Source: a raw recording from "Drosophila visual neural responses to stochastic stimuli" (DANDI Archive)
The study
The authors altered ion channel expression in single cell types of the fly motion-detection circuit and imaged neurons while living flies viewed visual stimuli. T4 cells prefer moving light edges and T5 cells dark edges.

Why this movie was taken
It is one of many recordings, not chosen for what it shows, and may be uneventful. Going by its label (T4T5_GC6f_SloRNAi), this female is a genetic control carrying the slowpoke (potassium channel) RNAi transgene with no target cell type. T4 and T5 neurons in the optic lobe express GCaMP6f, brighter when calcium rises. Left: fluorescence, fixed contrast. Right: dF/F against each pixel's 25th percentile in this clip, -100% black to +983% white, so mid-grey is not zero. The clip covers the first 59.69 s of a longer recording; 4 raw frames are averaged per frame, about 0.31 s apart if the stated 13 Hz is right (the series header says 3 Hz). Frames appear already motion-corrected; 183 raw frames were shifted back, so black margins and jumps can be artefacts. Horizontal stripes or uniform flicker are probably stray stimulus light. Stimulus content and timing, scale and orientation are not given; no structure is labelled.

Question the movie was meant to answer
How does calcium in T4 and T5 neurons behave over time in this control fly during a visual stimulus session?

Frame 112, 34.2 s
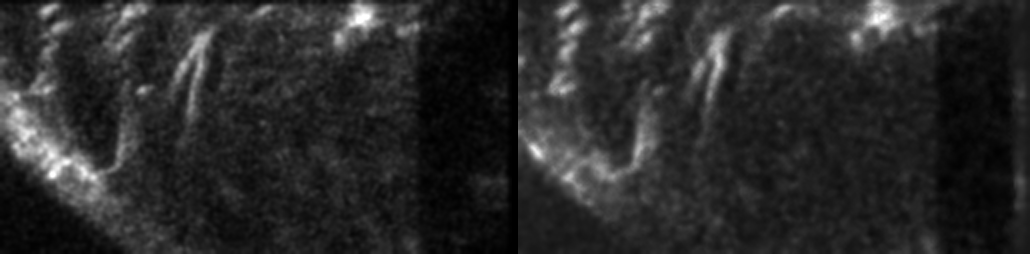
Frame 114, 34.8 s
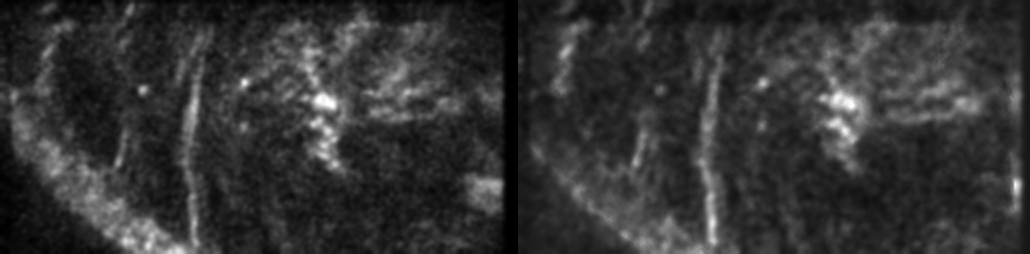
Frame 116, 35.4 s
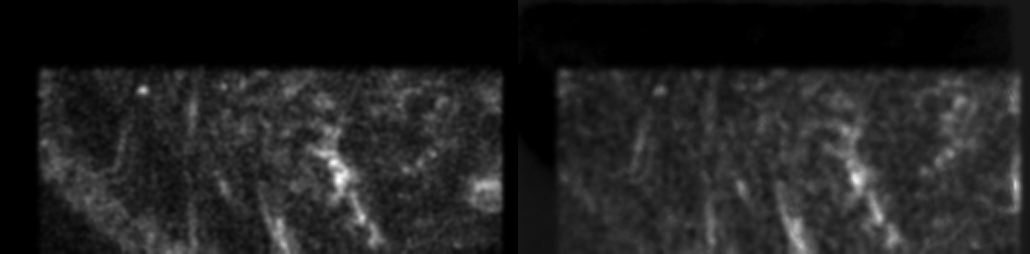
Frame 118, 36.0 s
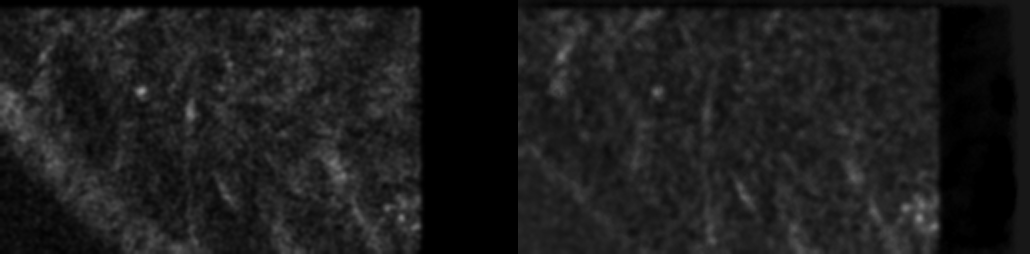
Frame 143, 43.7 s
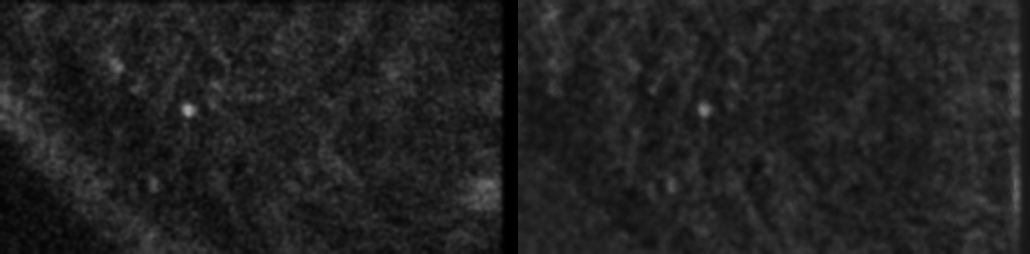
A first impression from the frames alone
The same neurites appear to respond twice in one bright-edge episode, about 3.5 s apart. Frames: the oblique processes near the far end of the band are strongly lit at 33.8-34.2 s, only faint at 36.0 s, and bright again by 37.2 s at nearly the same positions. Note 16 read the second event as cells reached last by the edge, but processes in these places had already fired early in the wave. The second peak (about 37.5-38.2 s) falls near or after the end of the background-light rise. Knowledge: one directional T4 response per passing edge is expected. Inference: either neighbouring axons of different subtypes or receptive fields share these bundles, or some cells respond again when motion stops or the edge leaves or changes the screen. A plane change at 37.2-37.8 s limits matching at the peak, but the second rise began before it.

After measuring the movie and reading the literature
Second flash probably comes mainly from neighbouring nerve fibres
When a bright edge swept past the fly, one small bundle of motion-sensing nerve fibres lit up twice about four seconds apart, but the brightest of its three visible fibres lit only once, and two of three flies with such a late flash suggest it comes from cells watching the end of the edge's path.

T4 cells fire when a bright edge crosses their patch of the visual field, so activity should pass once through the tissue per sweep. The first reader saw oblique neurites near one end of the labelled band light at 33.8 s, fade, and light again by 37.2 s.

Both episodes are real. A box on the bundle rises from about 180 to 652, returns to 262, then reaches about 620; frames 115-117 are blank there. Of three resolved strands, the brightest in the first episode has no resolved peak in the second; the other two peak in both at matching positions. A neurite to the right fires only once.

Could processing have produced it? Four raw frames are averaged and smoothed by 1 px, so neighbouring axons can merge into one strand and a false 'same neurite' is possible. The second rise precedes a focal change, but its peak does not. The clip holds two complete bright sweeps; the third is cut off.

What speaks against my explanation comes first. If the late cells look at one end of the edge's path, they should fire early in the reverse sweep. In the main movie they do not clearly do so (map correlation 0.07); their larger peak in the first sweep comes near its end, at frame 43, as a stop response might. Strands could not be followed into that sweep because landmarks match poorly (0.27-0.42).

For it: six movies share the stimulus schedule. The order of activation reverses between sweeps in 4 of 5 measurable movies; other2 gives the opposite sign by that measure, although its frames look reversed. Three of six movies have a late burst. In two of those three, its map matches the map early in the first sweep (0.84 and 0.39, against nulls of 0.12 and 0.07), with about 70% of pixels shared. In none of the three is there a burst after the first sweep.

I therefore favour, at about 70%, neighbouring axons with different receptive fields sharing bundles. The episodes and maps are seen; receptive-field position, T4 identity and edge direction are inferred and untested. The nearest paper opened, PMC6797552, reports by electron microscopy that chiasm bundles carrying T4 fibres contain neurons from multiple columns, which makes such sharing expected; it does not show that these neurites lie there. What remains open is whether two strands truly respond twice. That needs unaveraged frames, the stimulus log and single-cell labelling. The source paper could not be opened. Interest is low.

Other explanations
(1) Response to motion stopping or to the final luminance, in cells already driven by the edge: about 13%. For: second event peaks at the light plateau; in the main movie the same pixels also peak near the end of the first sweep (frame 43). Against: no separate burst after the first sweep (0 of 3); in other2 and other5 the late group fires at the START of the first sweep. (2) Genuine double response of the same axon to one edge (two-peaked field, or a second edge in the stimulus): about 10%. For: strands at 25 and 38 peak twice; other2's late pixels show two bumps in both sweeps (519 and 387; 319 and 637). Against: single axons are not resolved; no stimulus log. (3) Focus or registration artefact: about 7%. For: landmark match falls at 123-124; only 2 other movies repeat. Against: rise at 120-122 with match 0.79-0.91. Needed but not possible here: unaveraged frames, stimulus log, single-cell labelling, later repeats (third sweep is cut off at frame 195).

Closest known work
Nearest opened: PMC6797552 (passages read), EM of the second optic chiasm: T4 cell body fibres run in medulla-lobula bundles, and 'one bundle contains neurons from multiple columns'. Same: neighbours in one bundle can serve different columns. Differs: anatomy only; these neurites are not shown to lie in that chiasm. Left as new: at most the timing of two strands, unresolved. PMC5582866 (passages read): T4/T5 direction selectivity about 0.8 in all layers, gratings and ON/OFF edges; no two-episode bundle. PMC12488493 (passages read): T4 preferred directions and field of view; anatomy and H2 recordings. PMC5047565 (abstract only): topographic T4/T5 terminals in the lobula plate. PMC9474608: source, not readable.

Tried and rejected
Pure focus artefact: rejected for the rise, not for the peak. General stop response: not supported (0 of 3 after the first sweep), not excluded in the main movie. Rigid shift of event 1 explaining event 2: best NCC 0.57 at a 22 px shift that landmarks exclude. Early-L1 test: fails in main; tiny r, just above null, in other3, other4 and other6 (0.11, 0.09, 0.07), which have no late burst, so not counted. Tracing the three strands into the first sweep: landmark match only 0.27-0.42, so strand identity there is not usable; taken at face value all three rise (strand 38 to 983 at frame 43). Wide ROI suggested clean repetition; the profile did not.

